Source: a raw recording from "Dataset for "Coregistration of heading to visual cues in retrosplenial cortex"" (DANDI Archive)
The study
The authors image calcium activity in posterior dysgranular retrosplenial cortex of awake, head-fixed mice inside a round, air-floated chamber with visual cues on its wall, to ask how this cortex aligns the sense of heading with visual landmarks. Across the collection, heading relative to the wall changes by motor, by the mouse's paws or by turning the mouse; local excitatory neurons or incoming axons are imaged.

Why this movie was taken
It is one of many recordings, not chosen for what it shows. A motor turns wall and floor around female mouse SKKS090, with the second of two wall-cue sets swapped between recordings; first rotation block, lit according to the protocol. Excitatory neurons express GCaMP6s (Slc17a7-Cre transgenic; brighter when calcium rises). One two-photon fluorescence panel, 1.63 µm per pixel, 150 frames over 0-59.6 s (0.4 s each, using the paper's 10 raw frames/s; the file states about 20). Heading starts at 69° and advances about 30° every 1.5 s; full turns end at 17.9, 35.8 and 53.5 s. Cue positions were not recorded. Four raw frames are averaged per frame, the centre is cropped and downsized, sideways motion corrected, lightly smoothed, contrast fixed; focus shifts remain. The picture may be rotated or mirrored.

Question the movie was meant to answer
Does the activity of individual neurons vary with heading relative to the wall cues, and is any such pattern repeated from turn to turn?

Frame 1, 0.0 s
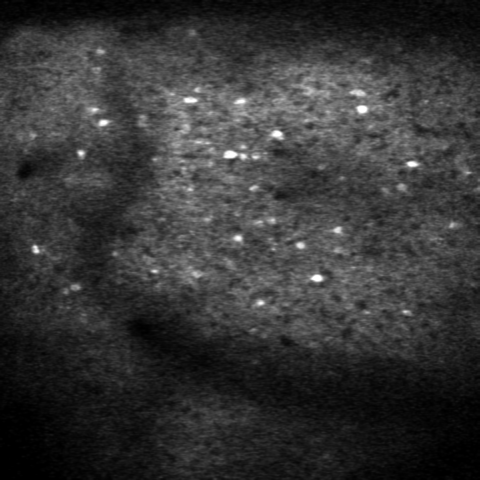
The excitatory neurons of posterior dysgranular retrosplenial cortex sit where visual input meets internal heading signals. In other work, head-direction circuits maintain a heading estimate from vestibular and self-motion signals, and landmarks correct its drift. Retrosplenial cortex is thought to help link the two, partly through neurons that respond when particular landmarks occupy particular positions around the animal. Here the wall and floor turn while the head stays fixed, so vestibular input should report little rotation while the visual scene sweeps past. The test is whether a neuron's calcium rises at the same heading on each of the three full turns.

At heading 69°, activity already looks sparse. A few dozen compact, soma-sized spots stand out, including a cluster of one very bright cell beside two or three dimmer ones, and these probably mark cells with raised calcium after recent spiking. GCaMP6s decays over about a second or more, so some of this may predate the recording, and strong indicator expression could also make a resting cell bright. Between them, fine mottled neuropil glows with dendrites and axons, and small dark spots are probably quiet somata or capillaries. The broad dark bands are probably shadows of surface blood vessels. One frame cannot show tuning.

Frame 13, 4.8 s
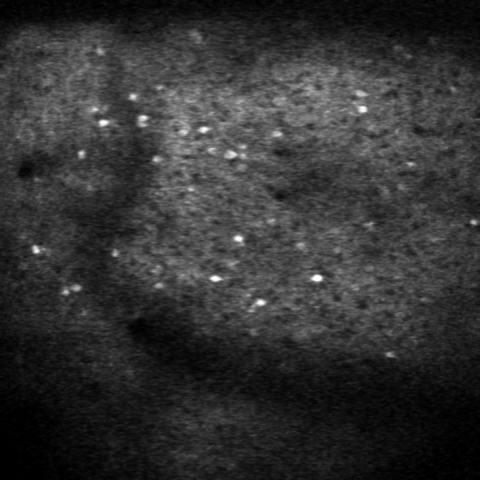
The set of active neurons turns over as the wall carries heading from 69° to about 165°. A cell near the lower vessel shadow, indistinct at 1.6 s, is bright by 2.4 s (roughly 100-117°) and stays bright. By 3.2 s, near 133°, a close pair beside the other vessel shadow and a cell a short way from the original bright cluster have joined it. Meanwhile two neurons above that cluster fade into the neuropil, and several others, including the cluster's brightest cell, dim over seconds, as expected when spiking stops and GCaMP6s decays.

Rises and falls intermingle while some somata stay bright and the vessel shadows hold, so a focus shift is unlikely to explain most of this. The steady cells may be firing continuously or simply have high resting fluorescence. This handover fits neurons driven by different parts of the passing scene, but spontaneous activity, arousal or movement could produce it too. Repetition about 17.9 s later would favour heading tuning.

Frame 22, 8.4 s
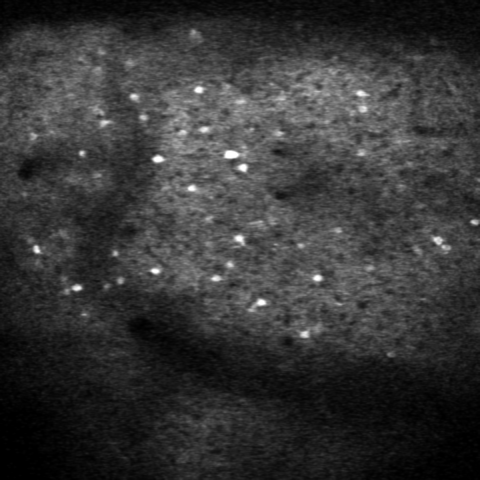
A second group of neurons is recruited as heading moves from about 165° to 238°. The original cluster's brightest cell, which had been dimming, abruptly brightens again between 6.0 and 6.4 s (about 190-198°) and stays bright, probably because renewed spiking is refilling it with calcium. By 8.0 s, near 230°, the neighbour just below it has joined, along with scattered cells beside both vessel shadows and another nearer the upper edge; a further cell appears at 8.4 s. Meanwhile one of the close pair beside the vessel shadow fades, and a steady cell lower in the field dims after 6.4 s.

Near-synchronous recruitment of scattered cells, without matching neuropil brightening, could reflect shared input from a passing cue, though a movement or arousal burst remains possible. The cluster cell was also bright at 69°, so a single narrow preferred heading fits it poorly, unless that first brightness was left over from before recording. It may respond to two parts of the scene, or independently of heading.

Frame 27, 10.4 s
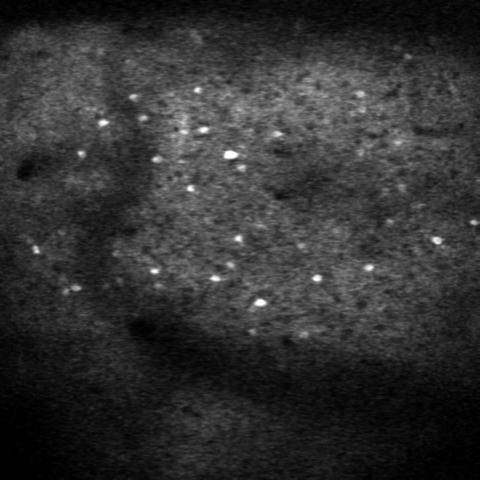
Part of the second group falls quiet as heading moves from 238° to about 278°, while a few other neurons take over. The neighbour just below the cluster's brightest cell declines steadily over the two seconds, as do a cell beside the left vessel shadow, a pair near the upper right and a cell by the lower shadow. That gradual loss fits spiking that has largely stopped while GCaMP6s calcium signals decay. The brightest cell stays high, so these adjacent neurons share an onset but not a duration, probably because it keeps firing.

Meanwhile a lower-right neuron, barely visible at first, rises from about 9.2 s (near 254°) and stays bright, and a cell right of the cluster strengthens by 10.0 s. These opposing changes argue against focus drift alone. Brief, staggered activity is compatible with cues passing one after another, but only the next turn can separate heading tuning from a passing burst.

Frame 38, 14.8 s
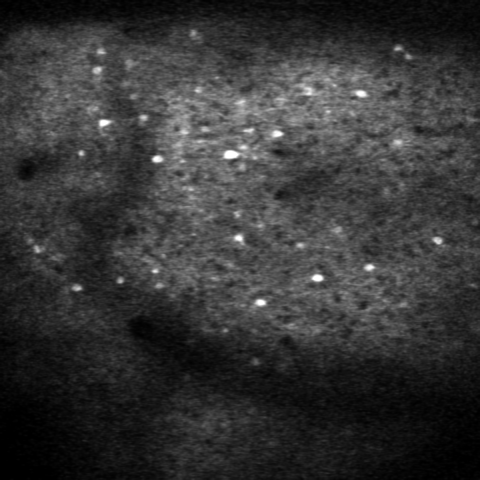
Retrosplenial activity passes to a third group of neurons as heading runs from 278° through 0° to about 7°. Leftover members of the earlier groups fall quiet first: a cell below and left of the cluster is nearly gone by 12.0 s, and others near the upper edge, lower vessel shadow and right side fade more slowly, consistent with GCaMP6s decay after spiking stops. A lower-right neuron strengthens until 12.0 s (near 310°) and stays high, while two cells beside the left vessel shadow's upper end emerge by 13.2-14.0 s.

The cluster's brightest cell dims until about 12.8 s, then recovers by 14.8 s, as several neighbours and a cell at the left shadow rise after 14.0 s (350-7°). So its activity was not simply sustained. Shared cue input could recruit these cells together, but fine neuropil specks also brighten there at 14.8 s, so arousal, movement or a slight focus shift may contribute. The second turn has not begun, leaving tuning untested.

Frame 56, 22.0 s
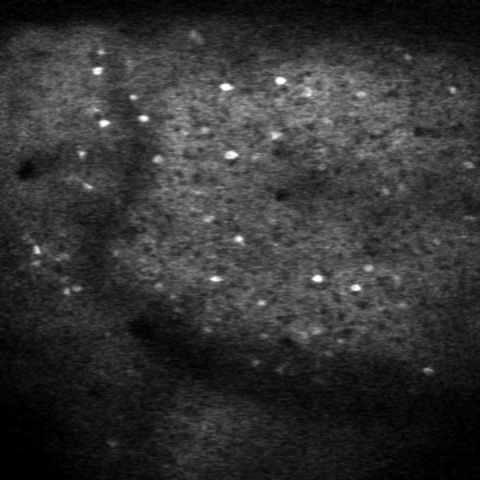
The second turn begins at 17.9 s, giving the first test of repetition, and a few neurons pass tentatively. The cluster's brightest cell is strong as heading again passes 69°, then is smaller and dimmer by about 152°, much as on turn one. Its earlier brightness at 69° is therefore less likely to have been only a leftover from before recording. If heading drives it, it should brighten again near 24 s. The neuron above the lower vessel shadow that switched on near 117° on turn one also fires again, rising in two steps near 98° and 140°.

Around them, activity keeps changing hands. The cluster cell's upper neighbour peaks at 16.0 s and fades, as does a cell at the right; others dim more slowly, as expected from GCaMP6s decay. One neuron near the top emerges by 17.2 s (55°) and strengthens, and a second beside it becomes bright between 19.6 and 20.8 s (103-127°). Both were dim at these headings on turn one, so their firing is new rather than repeated. A lower-right neuron becomes strong over the same 103-127°; on turn one the same cell rose only weakly, near 133°. Some somata stay bright throughout, arguing against narrow tuning in those.

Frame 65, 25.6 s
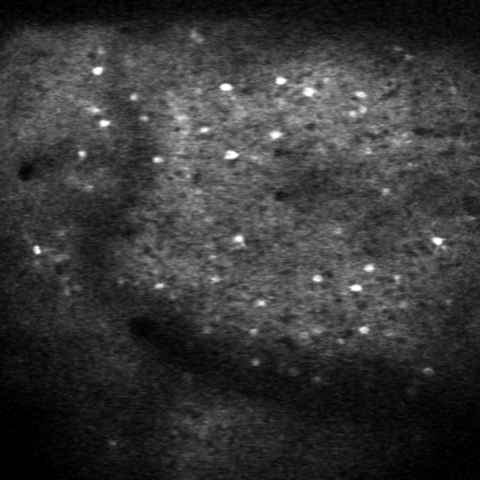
Retrosplenial activity moves to another scattered group as heading passes from about 151° to 224° on turn two. A neuron near the upper edge and one at lower right strengthen by 23.2 s (175°). By 24.4 s (199°) a close pair at upper right and a cell near the lower vessel shadow emerge, and by 25.6 s a barely visible neuron at the far right is bright. Meanwhile a cell beside the left vessel shadow and another in the lower middle fade over seconds, consistent with GCaMP6s decay after spiking slows.

The far-right neuron gives the clearest repeat so far: it rose at 223-239° on turn one and rises at about 216-224° now. The cell near the lower shadow was dim at these headings on turn one, so the group as a whole is not simply replayed.

The central neuron, the original cluster's brightest cell, dims until its dark nucleus shows inside a brighter rim, then brightens again by 25.2-25.6 s (about 216-224°). On turn one it rekindled at 190-198°, so the predicted return near 24 s is only roughly met. Some upper neuropil brightens then too, so arousal or a slight focus shift may contribute.

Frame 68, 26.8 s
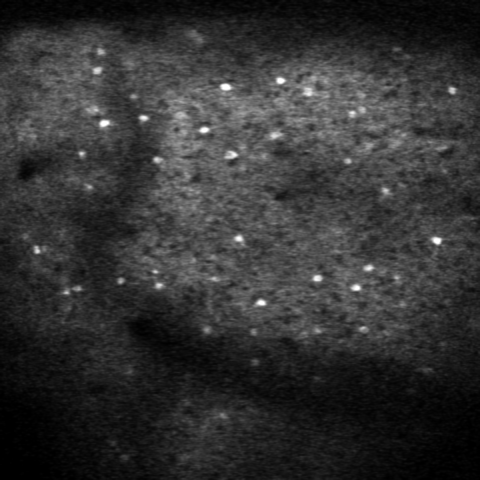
Another partial handover occurs as heading passes from about 224° to 248° on turn two, with quick onsets beside slower losses. By 26.0 s (232°) a neuron beside the left vessel shadow and one at the far upper right have brightened abruptly, probably from bursts of spiking, and both stay bright. A cell in the lower middle strengthens more gradually, and another emerges right of centre at 26.8 s. Meanwhile several upper neurons and one near the lower vessel shadow fade over about a second, as GCaMP6s decay would predict once spiking slows.

Turn one also brought a burst of recruitment near 230°, but largely in other cells. The far upper-right neuron stayed dark then, and this left-shadow neuron did not rise, although others along the same shadow did. The time of recruitment may repeat, but these two cells' responses do not.

The central neuron dims to a ring again, so its brightening at 25.6 s was brief. Neuropil dims slightly, so arousal or focus may contribute, but opposing changes argue against either alone.

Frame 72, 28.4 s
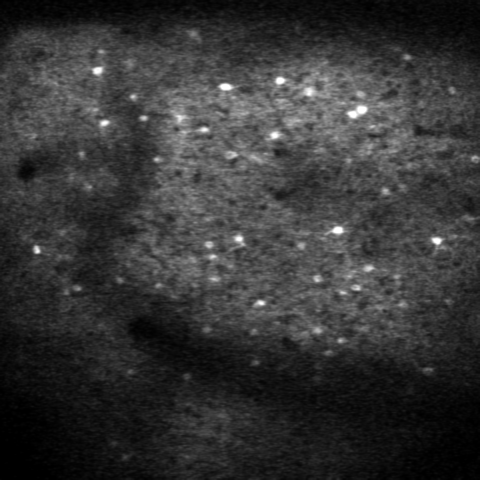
Another group of retrosplenial neurons is recruited as heading moves from about 248° to 280° on turn two. A neuron right of centre emerges by 27.6 s (264°) and is very bright by 28.4 s, and a close pair at upper right climbs from 28.0 s (272°), probably through bursts of spiking. Two weaker cells appear beside the steady lower-middle neuron. Meanwhile the far upper-right cell recruited at 26.0 s fades, as do two lower-right neurons, one by the lower vessel shadow and the central ring-shaped cell, consistent with calcium decay as spiking slows.

None of the strongest risers repeats turn one. Over these headings the right-of-centre neuron was dim then, one member of the upper-right pair was fading, and its partner was dim. That weakens the case for consistent heading tuning in all three.

By 28.4 s, fine processes, probably dendrites, show on several bright cells, including some bright throughout. Calcium may be rising in them, but a slight focus shift could also reveal them together.

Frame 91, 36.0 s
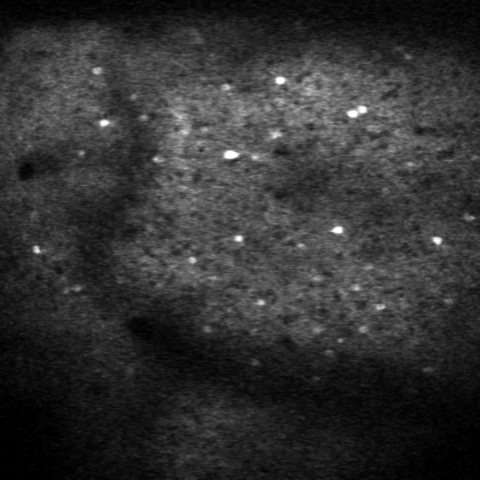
The central neuron that had faded to a ring refires strongly and becomes the brightest cell in its area. Its soma begins brightening by 29.6 s (about 304°), is intense by 30.8 s (328°) and stays so at 36.0 s (73°), through more than 100° of rotation. That outlasts a single GCaMP6s transient, so repeated spiking probably sustains it, perhaps driven by one broad cue or by an internal state unrelated to heading. The same rise near 47.5 s would favour heading.

Briefer responses accompany it: a neighbour to its right and a lower-left cell appear by 33.6 s (25°), then dim by 36.0 s. An upper neuron fades gradually throughout, and the two weaker lower-middle cells by about 32 s. The right-of-centre neuron and upper-right pair stay bright into turn three, arguing against narrow tuning there.

The lower-middle cell's fine process vanishes by 29.6 s, but the right-of-centre cell's persists to about 30.8 s, so one focus shift explains both poorly.

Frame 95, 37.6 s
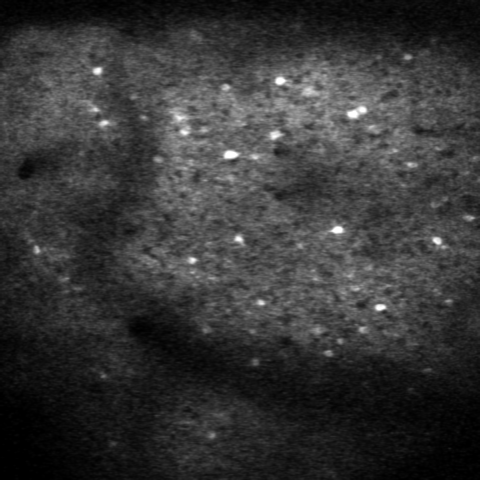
Early in turn three, a few retrosplenial neurons fire again while others nearby fall quiet, as heading moves from about 73° to 105°. A lower-right neuron, dim at 36.0 s, is bright by 36.8 s (89°) and stays so, probably because a burst of spiking loaded it with calcium faster than it can be cleared. A cell beyond the lower vessel shadow appears at the same time. An upper-left neuron brightens by 36.8 s as its neighbour below dims, so a focus shift explains that area poorly. A pair right of the left vessel shadow and a cell up and right of the central neuron climb more slowly, to 37.6 s.

This lower-right neuron is not the one that fired near 103-127° on turn two, which lies about 50 µm away and is still dim. It was itself quiet at these headings on turns one and two, so its burst shows no heading repeat.

The central neuron, right-of-centre cell and upper-right pair stay bright, which further weakens narrow tuning for them.

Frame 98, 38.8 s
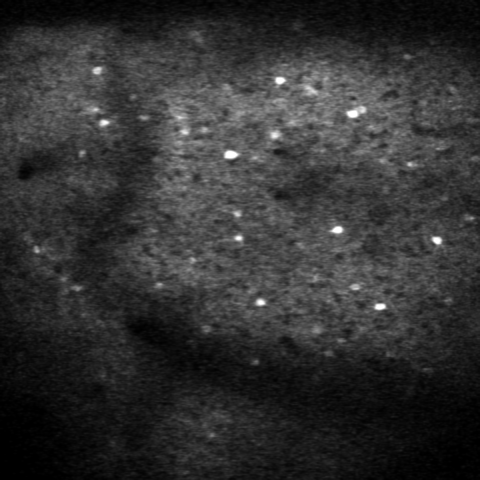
A lower-right neuron fires again at a heading where it has fired before, as activity keeps changing hands from about 105° to 129° on turn three. It brightens by 38.0 s (113°); the same cell came on near 103-127° on turn two and weakly near 133° on turn one. That is a recurrent onset, though the cell also rose near 336° on turn two, so heading is at best part of its drive. The lower-middle neuron brightens at 38.0 s too and keeps strengthening.

A neuron barely visible at 38.0 s, below the central one, is distinct by 38.4 s (121°) and holds, probably after a short burst of spiking. Meanwhile the pair right of the left vessel shadow, which had been climbing until 37.6 s, fades along with a lower-left cell over about a second, fitting GCaMP6s decay.

At upper right, one member of the close pair dims from 38.4 s while its partner stays bright. They can fire independently, so tuning must be judged cell by cell. The central and right-of-centre neurons remain bright.

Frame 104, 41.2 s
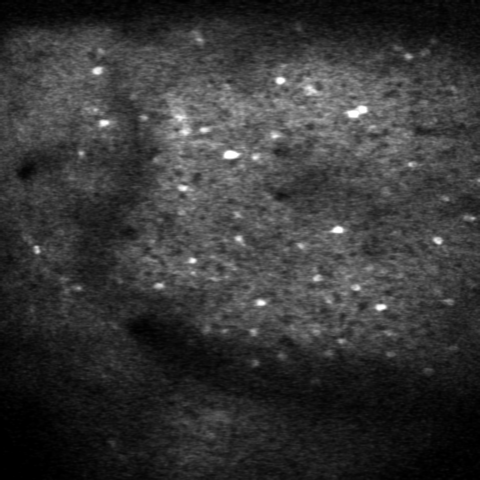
Another staggered recruitment spreads through the patch as heading moves from about 129° to 177° on turn three. A neuron above the lower vessel shadow starts rising at 39.2 s (137°), is bright by 40.0 s and then eases off, the fast-rise, slow-decay shape expected when GCaMP6s follows a short burst. A cell below and left of the central neuron appears at 39.6 s and strengthens to 41.2 s, while the central neuron's right-hand neighbour peaks near 40.8 s. Meanwhile the two cells below the central neuron dim gradually.

At upper right, the dimmed pair member refires by 40.4 s (161°). The pair emerged near 199° on turn two and climbed again near 272°, so this return argues against one stable preferred heading for that cell.

By 41.2 s several weak somata appear together, including some along the lower vessel shadow. Shared input or arousal could recruit them, but quiet dark somata also look crisper, so a slight focus shift may contribute.

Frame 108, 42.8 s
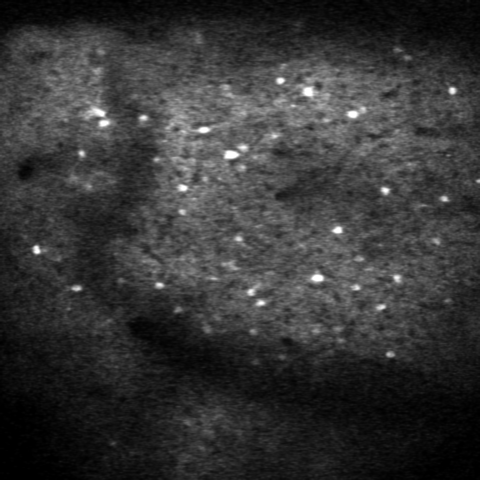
The largest joint recruitment so far sweeps the patch as heading moves from about 177° to 209° on turn three. Between 40.8 and 42.4 s about a quarter of the measurable neurons brighten and the neuropil brightens with them, so a strong shared input, a movement or a surge of arousal is likelier than many separate responses. A far upper-right neuron and one right of centre appear by 41.6 s (185°) and strengthen, while a lower-middle cell jumps to high brightness by 42.0 s. Beside the left vessel shadow, a neuron brightens within one frame at 42.0 s (193°), together with a short process, so calcium probably rose in its dendrite as well as its soma. Meanwhile an upper-left cell and one below and left of the central neuron fade over about a second.

The far upper-right neuron, the right-of-centre one and another cell along the left shadow also rose together at 26.0 s, near 232°, and rise together again now. The trio repeats better than its onset heading, suggesting shared input only loosely tied to the wall. The left-shadow neuron that flashes at 42.0 s was nearly silent then, so it is not part of that group.

Next to the steady central neuron, one neighbour rises as another fades; a small focus shift could contribute to that swap.

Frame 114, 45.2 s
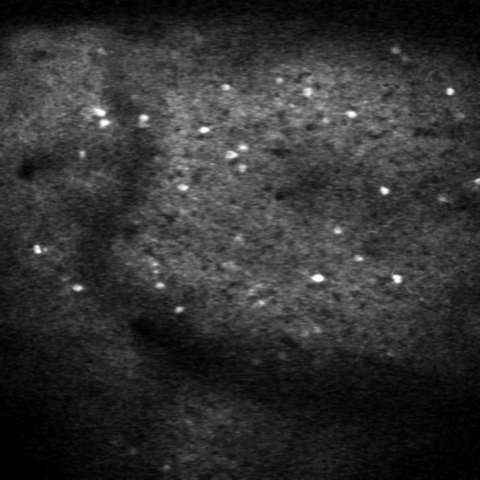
The central neuron's long bout of activity is winding down as heading moves from about 209° to 258° on turn three. Its soma, high since about 30.8 s, shrinks and dims from about 43.6 s, as GCaMP6s decay would predict once spiking slows. This sets up the earlier test: if heading drives it, it should refire near 47.5 s.

Other cells stop too. Two neurons near the upper edge, the right-of-centre cell and a lower-middle pair fade over one to two seconds. Meanwhile a lower-right neuron strengthens by about 43.6 s (225°), and a cell near the upper edge, the central neuron's lower neighbour and one along the lower vessel shadow become distinct by 44.4 s (242°), and all hold, probably after fresh spiking.

The lower neighbour peaked near 231-239° on turn one and peaks near 242° now, a repeat on two of three turns, since it stayed dim on turn two. The central neuron points the other way: on turn one it stayed high over these headings, so its decline weakens consistent tuning. Because the lower neighbour rises beside the falling central cell, arousal or general dimming explains little of this, though a small focus shift could contribute.

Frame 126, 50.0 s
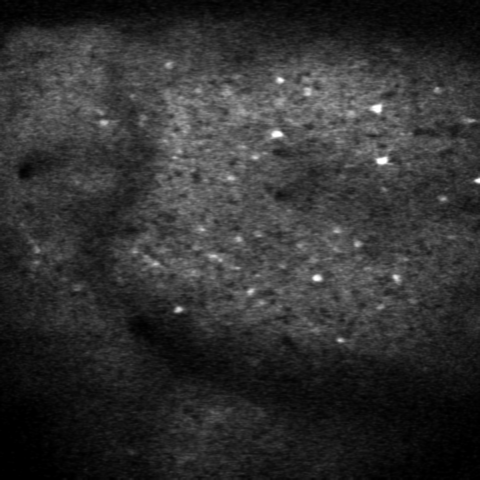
The central neuron fails the repetition test. It keeps fading from 45.2 s, is hardly above the neuropil by about 47.6 s (306°), and has not refired by 50.0 s (about 355°), headings at which it was intensely bright on turn two. Its long bout therefore more likely reflected an internal state or sustained input than stable heading tuning. The dark somata and vessels around it keep their places, so a lost plane is an unlikely explanation.

The loss is widespread: about a fifth of the measurable neurons, including its neighbours, several left-side cells and a right-hand neuron, fall over one to three seconds, roughly as GCaMP6s decay would predict. Three others take over in sequence: a right-hand cell rises at 46.0 s (274°) and is intense by 46.8 s, one above it strengthens until it is clear by 47.6 s, and one up and right of the old cluster flares by 49.2 s (339°). All stay bright, probably through repeated spiking. The first two were dark until now, so they repeat nothing.

The third is the best candidate for heading tuning yet. It also strengthened at about 350-0° on turn one and near 336° on turn two, and was weaker through most of the other headings.

Fine processes sharpen near the left shadow, so some focus change remains possible.

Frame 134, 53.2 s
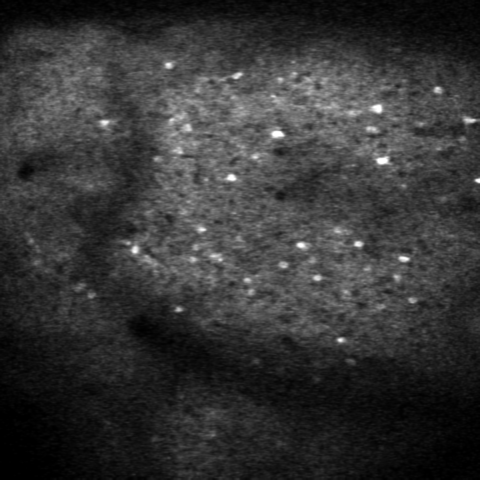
A neuron down and left of the cell that flared at 49.2 s fires strongly as heading moves from about 355° to 61°, nearly completing turn three. Faint at first, it rises by 51.6 s (about 28°), is bright by 52.0 s and stays so, probably because repeated spiking sustains its calcium. Another cell lower down peaks near 52.0 s and then dims, a briefer response. Meanwhile a neuron near the upper edge and a lower-right one fade over one to two seconds, fitting GCaMP6s decay. The cell that flared at 49.2 s stays bright throughout, as it was over these headings on turn one.

By 52.8 s (53°) several lower neurons and one beside the left vessel shadow brighten nearly together. Shared cue input or arousal could recruit them, but some steadier somata also dim near 51.6-52.0 s and return then, so a brief focus shift probably contributes. The first neuron's rise is safer evidence of calcium, since it brightened while those others dimmed. It stayed dark at these headings on turns one and two, so its firing is not a repeated heading response.

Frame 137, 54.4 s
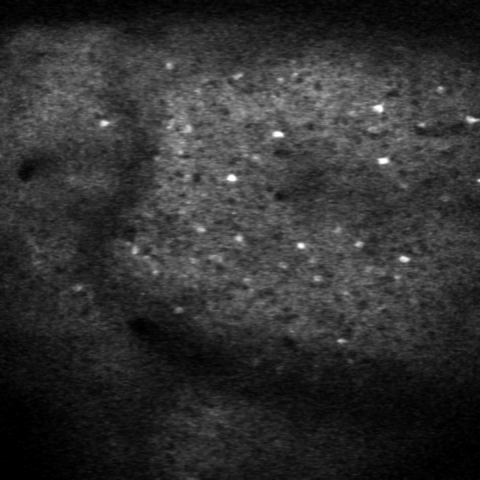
A broad group of weakly active retrosplenial neurons falls quiet as turn three finishes and heading runs from about 61° to 87°. Several lower cells that brightened together near 52.8 s fade over about a second, as does the cell beside the left vessel shadow, fitting GCaMP6s decay after a short shared burst. However, cells near the upper edge and far along the lower vessel shadow dim too, so falling arousal or a slight focus shift probably contributes.

One neuron in the middle of the lower group does the opposite. It is barely distinct at 53.2 s, rises by 53.6 s (71°), peaks near 54.0 s and is still visible at 54.4 s. Since it brightens while its neighbours dim, a local calcium rise from a brief spike burst is the likelier explanation.

The neuron recruited at 51.6-52.0 s and several other very bright somata hold, so their activity outlasts the shared event. Without matched cells at the same heading on earlier turns, none of this establishes heading tuning.

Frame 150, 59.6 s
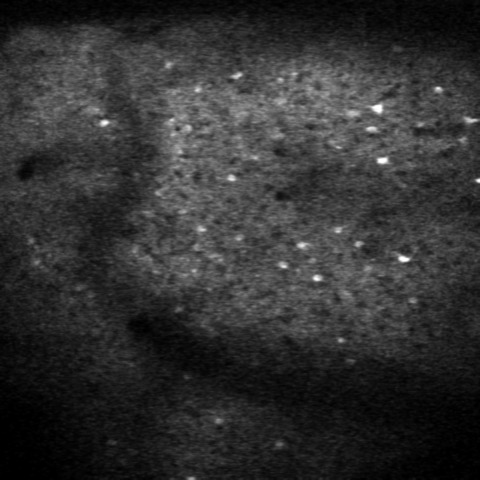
The last frames cover part of a fourth turn, from about 87° to 192°, and activity again passes between scattered retrosplenial neurons. The cell that flared at 49.2 s fades from about 55 s (roughly 100°) and is nearly lost in the neuropil by 59.6 s, while its partner down and left dims more slowly, fitting GCaMP6s decay as spiking slows. A lower cell brightens at 55.2 s with a short process, probably a dendrite sharing the calcium rise, then fades.

Several steady somata dim around 56.0-56.8 s and recover by 58.0 s, probably partly a focus shift. Yet a neuron beyond the left vessel shadow brightens then (119-135°) and fades afterward, favouring a real burst. A right-hand cell and a lower one are bright by 58.0 s (160°), and another lower neuron brightens strongly by 59.6 s.

The fading cell makes the best case for heading. It was bright from roughly 340° through 0° on all three passes, was also bright at 69° at the start, and weakened beyond about 120°, though its peaks vary and smaller rises occur elsewhere. Most neurons show nothing so consistent: compared turn by turn, the population repeats only weakly, and three turns are few.

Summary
Posterior retrosplenial cortex sits where visual landmarks can meet an internal heading estimate. Here wall and floor turned around a fixed head, so vestibular input should have signalled little rotation. Local excitatory neurons stayed sparsely active, with membership changing over seconds as cells brightened within a frame or two and faded over about a second or more, as GCaMP6s calcium signals do. On turn one, groups handed over near 2.4, 8.0 and 14.0 s. Turn two brought further staggered recruitment near 24.4, 26.0 and 28.4 s. The central neuron, the original cluster's brightest cell, then stayed intense from 30.8 s to about 43 s, through most of a turn, and was lost by about 48 s. The largest shared event came at 40.8-42.4 s, when about a quarter of the neurons and the neuropil brightened. Much of the active set then changed over: about a fifth of the neurons fell between 44 and 48 s and others took over, and of 83 cells active before 42 s only 24 were among the 47 active after 49 s. Weak cells brightened together near 52.8 s, faded by 54.4 s, and turnover continued to 59.6 s. Dark somata and vessels kept their places throughout, so this turnover was mostly real activity, although small focus changes probably contributed near 52 and 56 s.

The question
Weakly yes. Individual activity varied while heading changed, and a small part of it repeated. Compared at matched heading, cells' activity on different turns correlated by only 0.07 on average, but that exceeded the misaligned comparisons (typical spread 0.03), and 20 of 120 cells repeated individually where about 6 would be expected by chance. The best cell lies up and right of the original cluster: it strengthened near 340-0° at 14.4, 31.2 and 49.2 s, and weakened past about 120°. A far-right neuron rose near 220-240° on turns one and two, the central cell's lower neighbour peaked near 240° on turns one and three, and a lower-right neuron came on near 100-133° on all three, though also elsewhere. The central neuron is the counterexample. It was intense at 306-355° on turn two yet silent there at 47.6-50.0 s. Most variation therefore followed something other than heading, and three turns leave the individual cells provisional.

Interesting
1. Some neurons hold calcium high for many seconds, notably the central cell from 30.8 s. This could reflect persistent firing or internal state. I am confident of the bout, but not its cause, and its brightest pixels reach the top of the display range, so smaller changes within it are hidden. Recording pupil, whisking and paw movement, with darkness and stationary-wall controls, would separate these explanations.

2. Neighbours can act independently. The upper-right pair is bright together at 36.0 s, but one member dimmed from 38.4 s and only its partner stands out at 45.2 s. They may receive different inputs. I am fairly confident, though focus could favour one cell. Multi-plane imaging and correlations plotted against distance would test this.

3. A cell beside the left vessel shadow, one right of centre and one at the far upper right brightened together at about 26.0 s and again at about 41.6 s, near 232° and 185°. They may share input only loosely tied to heading. Confidence that they are the same cells is high, but two joint events, one inside the largest population burst, are thin evidence for a dedicated group. Traces over many turns would show whether their correlation persists after removing heading, movement and focus effects.

